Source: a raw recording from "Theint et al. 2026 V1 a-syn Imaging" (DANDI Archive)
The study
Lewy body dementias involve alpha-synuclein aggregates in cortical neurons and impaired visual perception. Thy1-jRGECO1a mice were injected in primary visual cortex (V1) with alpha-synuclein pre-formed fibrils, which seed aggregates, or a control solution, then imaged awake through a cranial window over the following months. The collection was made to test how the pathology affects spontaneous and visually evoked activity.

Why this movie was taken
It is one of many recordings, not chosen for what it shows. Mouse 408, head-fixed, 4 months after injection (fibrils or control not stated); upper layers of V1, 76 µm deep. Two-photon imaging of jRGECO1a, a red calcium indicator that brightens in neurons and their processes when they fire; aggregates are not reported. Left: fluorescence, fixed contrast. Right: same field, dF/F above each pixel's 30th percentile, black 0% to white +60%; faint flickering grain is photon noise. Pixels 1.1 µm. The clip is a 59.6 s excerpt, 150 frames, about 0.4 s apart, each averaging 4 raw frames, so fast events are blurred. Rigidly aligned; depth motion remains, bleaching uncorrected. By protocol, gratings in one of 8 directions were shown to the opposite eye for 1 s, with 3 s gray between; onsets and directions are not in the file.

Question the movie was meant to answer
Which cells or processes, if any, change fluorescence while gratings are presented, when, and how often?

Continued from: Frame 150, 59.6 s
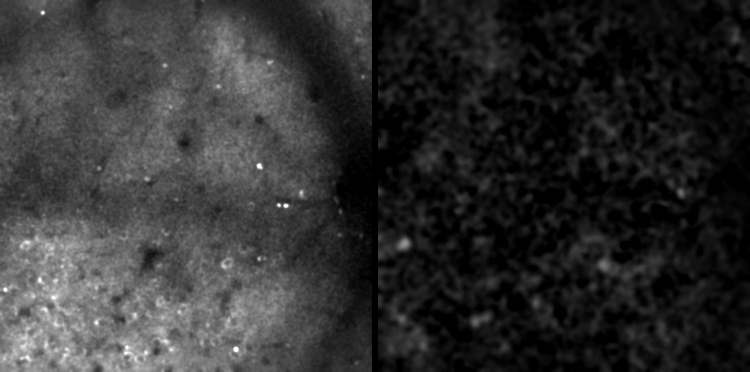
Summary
In V1, spikes open voltage-gated calcium channels, so jRGECO1a brightens in active somata and dendrites and fades within a fraction of a second once calcium is cleared. This plane crosses sparsely populated, layer 1-like neuropil and a soma-rich zone that is probably upper layer 2. Small, changing sets of neurons became active throughout the minute, without a population-wide burst, but their timing was not random: many sources, and the neuropil, followed the 4 s grating cycle. One ring-shaped soma fired repeatedly, at 0.4, 4.0, 10.0, 13.2-14.0, 16.0 and 20.0 s, then more weakly. A recurring group (a compact soma, a left-edge soma, a tapered process and the neuron with the curved dendrite) rose in varying combinations about 0.8 s after multiples of 4 s, as at 0.8, 4.8, 8.8, 20.8, 28.8, 40.8, 44.8 and 52.8 s. Others, such as a ring-shaped soma toward the upper right, favoured the later part of the cycle (2.8, 18.8, 27.2, 43.2, 54.4 s). Near the right, two neighbouring neurons fired together at 17.6 s and separately at other times. Field fluorescence was lowest 1.2-2.4 s after a multiple of 4 s in 14 of 15 cycles. Vessels, dark nuclei and bright puncta kept their shapes, so cells mostly appeared and vanished because their calcium changed, though small depth shifts cannot be excluded.

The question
Largely yes for which cells and when, though not for which direction. Of 126 soma- or process-sized sources, 58 carried more than a tenth of their fluctuation exactly at the 0.25 Hz grating rate; by chance fewer than one would. The same lock appears 200 µm deep in this mouse and in another mouse watching gratings, but not in this mouse or another in front of a black screen, so the stimulus cycle drives it. About two thirds of the locked sources peak 0-1.2 s after a multiple of 4 s, the rest at 2.4-4 s. A field-wide change in fine pattern just before each multiple of 4 s, lasting about 1 s, may mark the grating, but onsets are not in the file, so responses to grating, offset and gray cannot be named. Individual cells do not respond on every cycle: the compact soma exceeded 25% dF/F near its preferred time in 8 of 15. Other bursts, such as 10.0 and 14.0 s in the recurring soma, fall off its usual timing and may be spontaneous. Direction preference, arousal and fibrils versus control remain undecided.

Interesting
1. Compact puncta, including a pair beside the broad vessel, stay bright from 0.0 to 59.6 s and do not rise and fall with the neuropil. They are probably lysosomal jRGECO1a, as described in mouse V1 (PMC4846379), though lipofuscin is possible. I am confident they persist, not what they are. Spectral imaging and post hoc LAMP1 staining, with aggregate staining alongside, would help.

2. Locked cells fall into two timing groups, roughly 2 s apart. These could be grating-driven and gray- or offset-driven neurons, or cells held back while their neighbours respond. Confidence in the two groups is moderate; in the cause, low. Recording grating onsets and directions and averaging over many trials would settle it.

3. Neuropil falls by about a tenth of its fluorescence within 0.4 s at 18.0, 33.2 and 44.0 s, mostly in step with the cycle. Calcium in dendrites and axons is the likeliest source; the broad dark vessel brightens slightly in the same rhythm, so scattered or stray light may add a little. Confidence in a neural cause is moderate. Recording pupil and running, with a calcium-insensitive second fluorophore, would separate visual drive, arousal and residual motion.

